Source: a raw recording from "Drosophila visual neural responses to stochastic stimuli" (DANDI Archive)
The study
The authors imaged neurons of the motion-detection circuit in the optic lobe of living fruit flies by two-photon microscopy during visual stimulation. They altered ion channel expression in single cell types to ask how the timing of excitatory and inhibitory inputs relates to the speed tuning of motion detection. Mi1 is one of the excitatory inputs to T4, the direction-selective cells for light edges.

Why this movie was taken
It is one of many recordings collected to measure the responses of individual cell types in control and manipulated flies. This is a female control fly with no manipulation listed (Mi1_GC6f). The single panel shows GCaMP6f fluorescence in Mi1 neurons (930 nm excitation), brighter as calcium rises. The clip covers 0 to 59.69 s in 195 frames, each averaging 4 raw frames (about 0.31 s), so faster changes are blurred. Times assume 13 Hz imaging; the series header says 3 Hz, taken to be an error. It is an excerpt from late in the recording (raw frames 10499-11278 of 11577), smoothed by 1 px, with fixed contrast, enlarged 2x. Stored frames appear already motion-corrected, so black margins and jumps can occur; bleaching is uncorrected. Stripes or uniform flicker are probably stray stimulus light. Stimulus content and times, scale and orientation are not recorded. The clip was not chosen for its content and may be uneventful.

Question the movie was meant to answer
Does calcium in control Mi1 neurons change during the visual-stimulus session, and if so where and with what time course?

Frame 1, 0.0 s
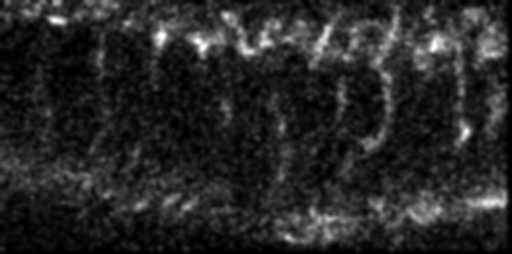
These are Mi1 neurons in the medulla of a living fly, a columnar cell type repeated about once per visual column. From other work, each Mi1 sends a neurite across the medulla, with dendrites in layers M1 and M5 and outputs in M9/10 [PMC6845231, PMC7655108]. Lamina neuron L1 hyperpolarizes and releases less glutamate when light increases. Relief of inhibition through glutamate-gated chloride channels, together with GABA-dependent inhibition elsewhere in the circuit, then lets Mi1 depolarize [PMC6845231]; calcium enters, and its terminals release acetylcholine onto T4 dendrites in M10. How quickly this excitation rises and decays relative to inhibition should help set the speeds T4 prefers, so the recording asks how calcium in unmanipulated Mi1 follows the stimulus.

The frame fits this columnar plan: thin, roughly parallel neurites link two arbor-rich bands, and several vanish partway, probably where they leave the optical section. The bands are probably different arbor layers, but without a recorded orientation I cannot say which is distal. One neurite carries a bright swelling between them, perhaps a local varicosity or side branch. GCaMP6f is visible in both bands and some connecting neurites, brightest in small patches. A single frame cannot separate active cells from those with more indicator or better focus, so this is only a reference state; activity must appear as change over time.

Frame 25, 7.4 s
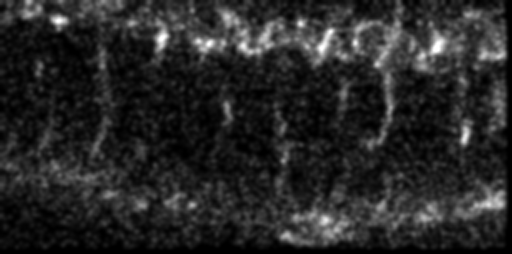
The Mi1 neurons show no calcium event over these 7 s. Both arbor bands fluctuate by only a few per cent once the diffuse glow is allowed for, and no column's two arbor layers rise and decay together. The brightest patches and the swelling keep a stable average, so they mark dense indicator, in-focus membrane or steady resting calcium rather than brief responses.

At 7.4 s two neurites at one end show more of their lower course and the shaft above the swelling looks fainter. Changes of this size are what photon noise and a slight sideways shift would give on thin, unchanging neurites, so they report neither calcium nor a clear change of focus.

The glow between the bands is uneven for the first 3.5 s and steadier afterwards. This is probably stray stimulus light, which suggests the fly was being shown something. In other work, Mi1 answers a 5 s flash with a calcium peak that settles to a plateau within 2 s [PMC6845231], so a strong, sustained response should survive the averaging, whereas responses to rapid flicker could be blurred or buried.

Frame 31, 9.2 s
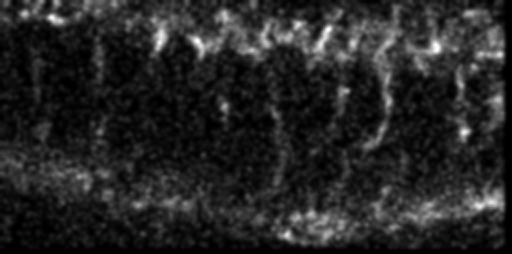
The Mi1 neurons again show no calcium event that stands out from the noise. Neither arbor band rises and decays as a whole, and the brightest patches and the hooked neurite keep roughly their intensity throughout.

The neurite with the swelling shows how far single frames can be trusted. Its shaft, faint at 7.4 s, is visible again by 8.0 s and about a sixth brighter than average at 9.2 s, while the swelling is then slightly below its average. Two neurites at the opposite end meanwhile look less continuous. None of these differences persists from frame to frame, as a calcium decay or a lasting focus change should, so photon noise on thin neurites explains them best.

Mi1 is thought to signal largely by graded depolarization, so a strong response would probably raise calcium in the arbors of a column together, and no column shows that here. Weak or brief responses could still be hidden.

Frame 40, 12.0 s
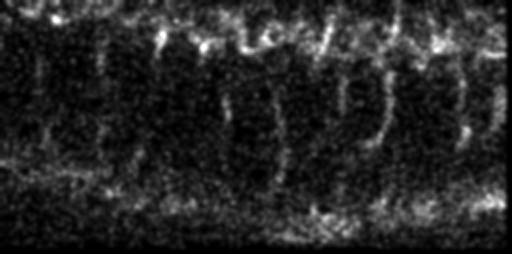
The Mi1 neurons remain without a resolvable calcium event: both arbor bands fluctuate only by a few per cent, and no column's arbors rise together and then decay. The swelling varies by about a tenth without a sustained rise, which fits steady calcium or dense indicator there better than a response.

The best local candidate is the oblique process in the denser arbor band, above the hooked shaft. It is 11-14% brighter at 10.8-11.1 s and below its average by 12.0 s. The hooked shaft does not follow it, being slightly dim at 10.8 s and slightly bright at 11.1 s. A rise near twice the usual fluctuation, in one of many processes, could easily be chance, though a small local calcium signal is possible. The apparent break between hooked shaft and band at 12.0 s is no larger than the noise.

Mi1 could still be responding: light-driven signals of opposite sign in different columns, or ones shorter than the averaging window, would be hard to see without stimulus-aligned averaging.

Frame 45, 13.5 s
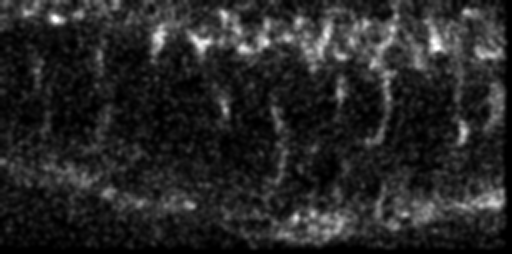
The Mi1 neurons still show no calcium rise that builds and decays across a column or along either arbor band. The patch of the denser band near the neurite with the swelling looks like a streak at 12.6 s, is broader at 12.9-13.2 s and brightens again at 13.5 s. These swings are only about 10% either side of its average, no more than photon noise gives a structure this small, and the swelling does not match them. They are not evidence of a calcium signal or of a process moving through focus.

The shaft of the same neurite is nearly a third dimmer than usual at 13.5 s, while the swelling is close to its average. A dip in one thin shaft for 0.3 s does not look like falling calcium in the whole cell.

Faint neurite segments can be followed just above the sparser band. This supports the idea that some shafts that seem to end partway run out of the optical section and probably continue toward the other arbor layer.

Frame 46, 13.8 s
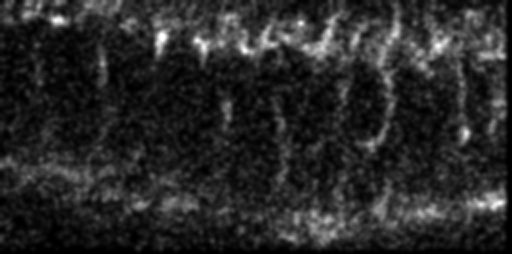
The Mi1 neurons still show no column-wide calcium response over this 0.3 s step. Neither arbor band changes by more than a few per cent.

The hooked neurite meets the oblique process in the denser band more smoothly than at 13.5 s, and the streak near the neurite with the swelling loses its compact shape. The short shaft beside the hooked neurite dims by about a third. That neurite's neighbours do not dim with it, and the swelling stays within its usual range.

Single-frame differences scattered among neighbouring cells are what photon noise produces when neurites this thin are imaged for a third of a second. They do not identify a calcium response, and they are too weak to show tissue movement. Whether the hooked shaft and the oblique process are one cell cannot be settled from one frame, though their alignment makes it plausible. Small, fast responses could still be hidden beneath the noise.

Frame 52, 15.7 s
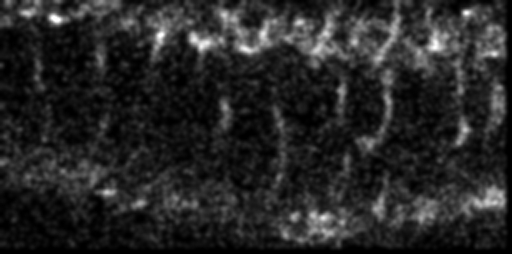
The Mi1 neurons still show no column-wide calcium response over these 1.9 s: neither arbor band rises and decays as a unit. The main local change is in the swelling, which is about a quarter brighter than average at 15.1 s, its brightest so far, and back below average by 15.7 s. Its own shaft does not brighten at 15.1 s and the nearby arbor patch is dimmer. A rise confined to one 0.3 s frame is within reach of photon noise, so I would not call it a response, though a very brief local signal is possible.

The short shaft beside the hooked neurite shrinks and lengthens between frames without any matching change in the arbors. Like the apparent gap at the top of the hooked shaft, this is too small and too brief to separate from noise.

Over longer stretches the hooked shaft joins the oblique process at a constant sideways kink. That fits one bending cell, although overlap of neighbours is possible. Its foot and the other neurite's swelling lie at similar depth, perhaps a level where Mi1 cells branch sparsely.

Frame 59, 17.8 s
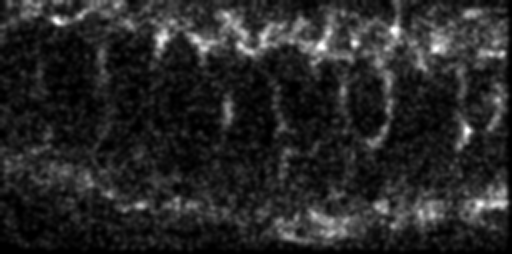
The Mi1 neurons still show no calcium response shared by a column's arbors or spreading along a band. At 17.8 s several distant structures look different from the frame before: the oblique process shrinks toward a spot, a bright patch at the far end of the denser band looks more drawn out, and a mid-field neurite appears as two offset pieces. The band intensities do not change with them.

These differences are no greater than expected from photon noise on an unchanged field. They therefore do not show the tissue moving to another depth, and they do not show depolarization either. The two pieces of the mid-field neurite lie along one course that stays visible when neighbouring frames are considered together, so they are probably a single shaft that bends slightly.

The swelling goes from slightly dim at 17.5 s to about a sixth brighter than average at 17.8 s. Its usual frame-to-frame variation is nearly as large, so this is not a resolvable calcium rise, and its dimming at 15.7 s was not a lasting decline.

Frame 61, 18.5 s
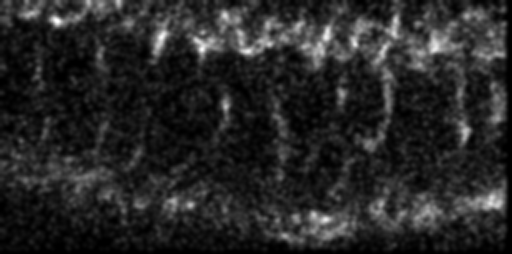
The Mi1 neurons still show no calcium response shared across a column or along an arbor band. The mid-field neurite is nearly continuous again by 18.2 s and the oblique process looks whole, reaching the top of the hooked shaft with a kink. Because the altered outlines of 17.8 s do not last, they are best read as noise in one frame rather than as a shift of the tissue and its return.

The lower segments near the sparser band and the small changes in the short shaft vary independently between neighbouring cells. A common depolarization would give these cells, or at least the two arbor layers of one column, a shared time course, and none appears. The swelling falls from above average to about a tenth below it by 18.5 s, without its shaft or the nearby arbors following, which is too small and isolated to call a calcium decay.

The repeated alignment of the oblique process with the hooked shaft makes a single cell likely, though overlap remains possible.

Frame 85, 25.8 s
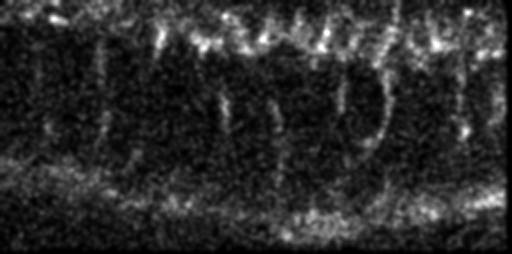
The Mi1 neurons are probably given a brighter stimulus within this interval, yet they show no clear calcium step. At 24.3 s the diffuse glow between and beyond the arbor bands rises by about a quarter within a frame or two and stays high to the end of the interval. It adds a similar amount to dark and bright tissue, as stray stimulus light should, rather than scaling with labelled membrane as calcium would. With that glow allowed for, neither band averages more than 2% above its earlier level during the bright period. In other work Mi1 calcium rises at light onset [PMC6845231].

Just before, from 21.5 to 24.0 s, the denser band is about 6% brighter than at 12-19 s in every column, and the sparser band about 4%. Fluctuating stray light may explain part of this; a weak shared calcium rise cannot be excluded, but it is near the limit of what can be measured.

The arbor patch near the swelling varies by no more than a fifth, and its brightest frame, at 23.7 s, has no matching rise in shaft or swelling. The swelling and the hooked shaft persist unchanged on average.

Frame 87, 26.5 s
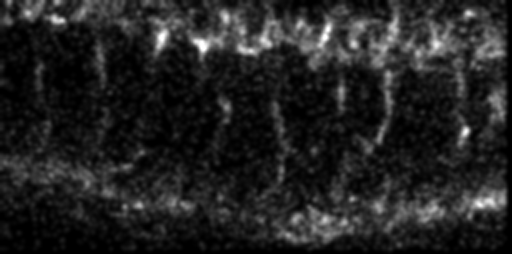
The Mi1 neurons lose their stimulus light here, and their calcium does not visibly fall. At 26.5 s the glow in the gap and beyond the sparser band drops by about 40% within one frame, ending a bright period that began at 24.3 s. A loss this even, reaching tissue with little labelled membrane, is stray light switching off rather than falling calcium. The 2 s bright period followed by darkness resembles the 2 s bright and dark periods seen in another control recording of this dataset, so it was probably a full-field light step, although the stimulus record is missing.

Mi1 is excited by light increase, so a strong ON response should have ended at this moment. With the glow allowed for, both arbor bands stay within about 2% of their usual level, so no light-driven calcium step or decay is resolved in them.

Against the darker background thin neurites look clearer, including the mid-field one, which can be followed almost to the sparser band. That gain is contrast. The changing outlines of the swelling and of the hooked shaft's top are within the noise.

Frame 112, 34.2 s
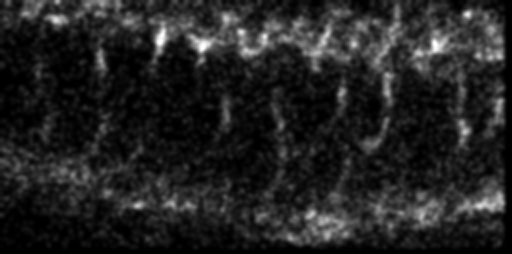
The Mi1 neurons show no calcium rise and decay shared by a column's arbors or a whole band over these 7.7 s, now in darkness as far as the background can tell. For the first 1.5 s the denser band sits about 3% above its usual level and then returns. This is opposite to the fall expected at light offset and too small to interpret. Steady, low background with steady arbors suggests resting calcium rather than driven activity.

The swelling is about a fifth brighter than average at 28.9 s and about a tenth below it at 34.2 s, with no persistent course between. Its shaft and the nearby patch do not follow, so noise is the simplest explanation.

With less glow the anatomy is easier to read. The hooked shaft joins the oblique process through a constant kink, and the break seen partway down it at 34.2 s does not last. The short shaft beside it bends away at its lower end, and a separate segment leads to the sparser band. That segment begins close to the hooked shaft's foot, so it more likely belongs to the hooked cell than to the short shaft.

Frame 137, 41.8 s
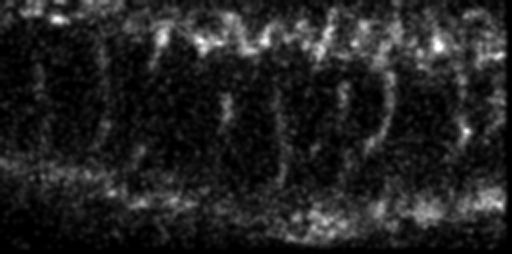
The Mi1 neurons still show no calcium rise and decay shared by a column's arbors or a whole band over these 7.6 s. The neurite with the swelling gives a clear test. At 38.2 s its shaft looks continuous and the nearby patch modest, and at 41.8 s patch and swelling look compact while the shaft looks broken. Measured over their whole area, patch and swelling are within a few per cent of their averages at both times and the shaft differs little, so the contrast is in the grain of single frames. The swelling's compact, elongated and forked outlines are likewise within photon noise on one fixed structure.

The hooked shaft's interruption at 34.2 s has closed, as expected if it was noise. Its foot turns sideways and is joined by a faint bridge to the segment that reaches the sparser band, while no signal links that segment to the short shaft. One Mi1 neurite that bends out of and back into the section, linking both arbor layers, is therefore the best reading, although a neighbouring cell could still supply the segment.

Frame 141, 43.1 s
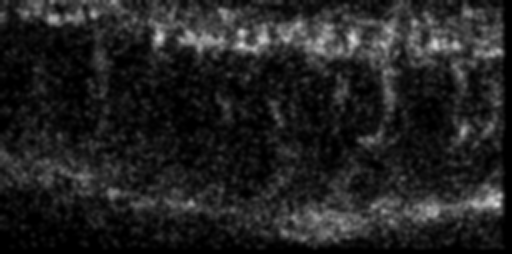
The Mi1 neurons show no calcium response shared by a column or band up to 42.8 s, then at 43.1 s the whole field changes at once. Most shafts fade by 20-30%, the swelling by about a third, and the denser and sparser bands by about 13% and 10%. Falling calcium across many cells could dim them, but the denser band does not simply scale down. Its brightest patches lose about a fifth of their signal while faint tissue between them gains, and its oblique outlines are replaced by rounder spots. This is the first clear change of layout in the clip, and a focal shift, or movement during the averaged frames, is much likelier than a loss of calcium.

Before that step the hooked shaft meets the oblique process, which crosses the denser band and continues beyond it. From other work, Mi1 ends in M10, so if this is one cell, the denser band is probably not M9/10.

The short shaft beside it curves away from the segment below at 42.5 s, so that segment more likely continues from the hooked shaft's foot.

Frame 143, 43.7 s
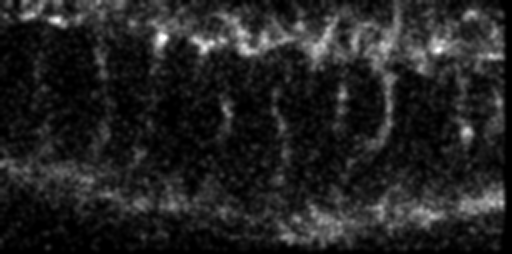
The Mi1 neurons regain their earlier layout within 0.6 s, which supports the focal shift or movement proposed at 43.1 s over a fall in calcium. At 43.4 s the swelling is already back to its usual brightness, but its shaft is still faint, the denser band is grainy, and both bands remain 10-15% low. The brightest patches are still dimmed while faint tissue between them is brighter than usual, and the image is displaced slightly sideways. By 43.7 s the oblique processes and compact patches return, the sparser band is within 1% of its usual level and the denser band within 4%; the swelling's shaft lags.

Both layers recover together, so timing alone would not exclude a shared calcium change. What argues against it is that outlines return, and that bright and faint structures had changed in opposite directions. A brief movement by the fly could displace the brain this fast, but that is a guess.

The hooked shaft again meets the oblique process, and its foot slopes on toward the segment that reaches the sparser band, which favours one bending main neurite.

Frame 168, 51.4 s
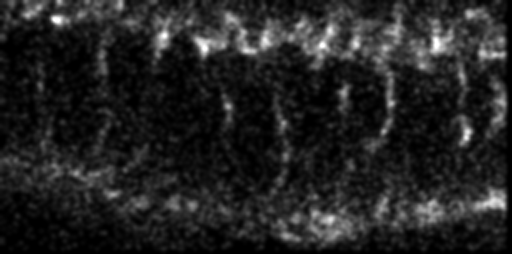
The Mi1 neurons show one brief change shared along an arbor band. At 45.2 s the denser band is about 9% brighter than usual for a single 0.3 s frame, in nearly every column, and by the next frame it is within 2% of normal. The sparser band rises by less than 2% and the dark gap hardly changes, so stray light is not the cause. A synchronous calcium signal in one layer is possible. However, one frame gives no time course, and it comes 2 s after the disturbance at 43.1 s, so a small return of movement or focus change is also plausible. Nothing comparable follows.

Otherwise the layout regained at 43.7 s holds. The swelling looks compact, forked, elongated and then crescent-shaped at 51.4 s, but its total brightness shows no lasting trend and the patch above does not follow it, so these outlines are probably noise on one stable varicosity or short branch.

The hooked shaft continues into the oblique process with a constant kink, and its foot comes close to the segment leading into the sparser band. One bending Mi1 neurite linking both arbor layers remains the best reading, although overlapping neighbours are possible.

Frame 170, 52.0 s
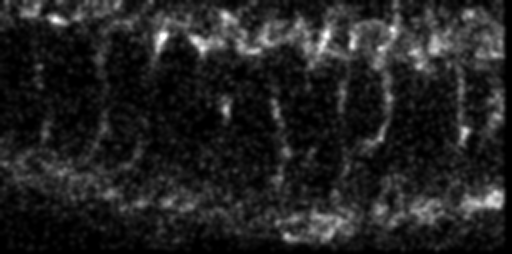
The Mi1 neurons still show no calcium rise shared by a column's arbors or a whole band over this 0.6 s. The neurite with the swelling looks continuous from the denser band to a compact swelling by 52.0 s, though its shaft has hardly gained brightness. The swelling and the arbor patch above it both move from slightly above to slightly below average. Shifts of this size recur between single frames throughout, so they show neither depolarization nor a change of focus.

Other thin neurites become easier to trace in this frame. The short shaft looks longer, reaching up toward the denser band, and the segment leading to the sparser band lies roughly below it. Considered over several seconds, though, the short shaft bends away at its lower end, and no signal bridges it to that segment, whereas a faint bridge joins the segment to the hooked shaft's foot. The hooked shaft therefore remains the better candidate for the cell that reaches the sparser band, with the sideways foot a bend in its course rather than an ending.

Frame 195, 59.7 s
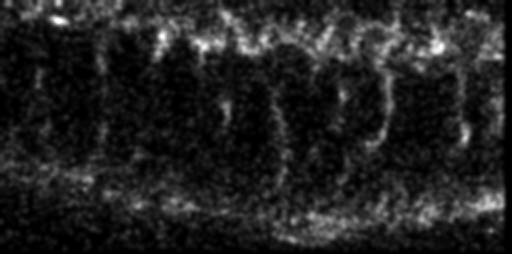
The Mi1 neurons end the clip as they began, with no calcium rise and decay shared by a column's arbors or a whole band over these 7.7 s. The swelling looks two-lobed at 54.5 s, smaller and dimmer at 57.2 s and crescent-shaped at 58.5 s, but its brightness moves only about 16% below to 10% above average, within its usual variation. The shaft and the arbor patch share no course with it, so this is noise on a stable structure rather than a response or a branch moving through focus.

The segment leading to the sparser band is still there, closest to the hooked shaft's foot, while the short shaft bends away from it. One neurite running from the oblique process through the hooked shaft to the sparser band remains the best reading.

Over the minute, Mi1 shows no resolvable calcium time course. With stray light allowed for, both bands are on average within 1% of the same level before 24 s and after 26.5 s, so neither bleaching nor the loss of light changed them. Mi1 need not be silent: brief or weak responses, or opposite ones in different columns, would need stimulus-aligned averaging to detect.

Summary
Mi1 neurons repeat once per medulla column and link several layers. From other work, a light increase reduces glutamate release from L1; with GABA-dependent inhibition also contributing, this lets Mi1 depolarize [PMC6845231], take up calcium and release acetylcholine onto T4. The movie shows this columnar plan: two arbor bands joined by thin shafts that are only partly in the optical section.

Over 59.7 s no column's arbors rose and decayed together. The shafts that seem to break, join or change outline are mostly photon noise on an unchanging field, not focus changes or calcium. Stray light gives the only clue to the stimulus: the background fluctuated around a middle level, rose by about a quarter at 24.3 s, and fell by about 40% at 26.5 s, then stayed low. The Mi1 bands did not follow. At 43.1-43.4 s both bands dimmed by 10-15% and the denser one became grainy; the layout was largely back by 43.7 s, so brief movement or a focal shift is likelier than falling calcium. At 45.2 s the denser band was about 9% brighter for a single frame. The swelling persisted, and the final layout matches the first.

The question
Partly at most: I saw no resolvable calcium time course in any Mi1 column or band. During the bright period (24.3-26.2 s) the bands averaged within 2% of their earlier level, and they did not fall when it ended. In other work Mi1 calcium peaks at light onset and keeps a plateau [PMC6845231], so a strong response to that light should have shown. A rise of roughly 15-25% lasting 1 s in one column would have stood out in most columns. In two other control recordings, arbor patches changed by 50-150% over seconds, so changes that large would have been seen here; movement was not ruled out there.

The best candidates are small: the 45.2 s frame, and a 4-6% slow brightening of both bands at 21.5-24.0 s. The first has no time course and the second may partly be uneven stray light. The movie cannot show that Mi1 was unresponsive, because stimulus position and content are unknown, these columns may lie outside the stimulated field, and 0.31 s averaging could hide fast or opposite-signed responses. Stimulus-aligned averaging per column is needed.

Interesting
First, Mi1 stayed flat through a probable light step at 24.3-26.5 s. The columns may view a region away from the screen, the fly may have adapted late in the session, or the contrast may have been too small. Confidence is moderate that the light changed and low for any cause. The stimulus log and a receptive-field map of these columns would decide.

Second, the oblique process continues beyond the denser band, and the hooked shaft appears to carry it on, through a faint bridge at its foot, to the sparser band. If this is one Mi1, the denser band is probably M1 or M5 rather than M9/10, which matters for deciding which signals reach T4. The swelling lies at a depth similar to the foot and might be a sparse side branch or varicosity. Confidence is moderate for the layer and low for the swelling. A layer counterstain, z-stack or single-cell label would settle it.

Third, the disturbance at 43.1 s resolves within 0.6 s, perhaps because the fly moved, and the brief brightening of the denser band follows 2 s later. In other work octopamine modulates the T4 inputs Mi4 and Mi9 [PMC6845231], so such moments might differ in physiology as well as focus. Confidence is moderate for movement and very low for modulation. Filming the fly while imaging GCaMP6f with a calcium-insensitive reference would separate them.

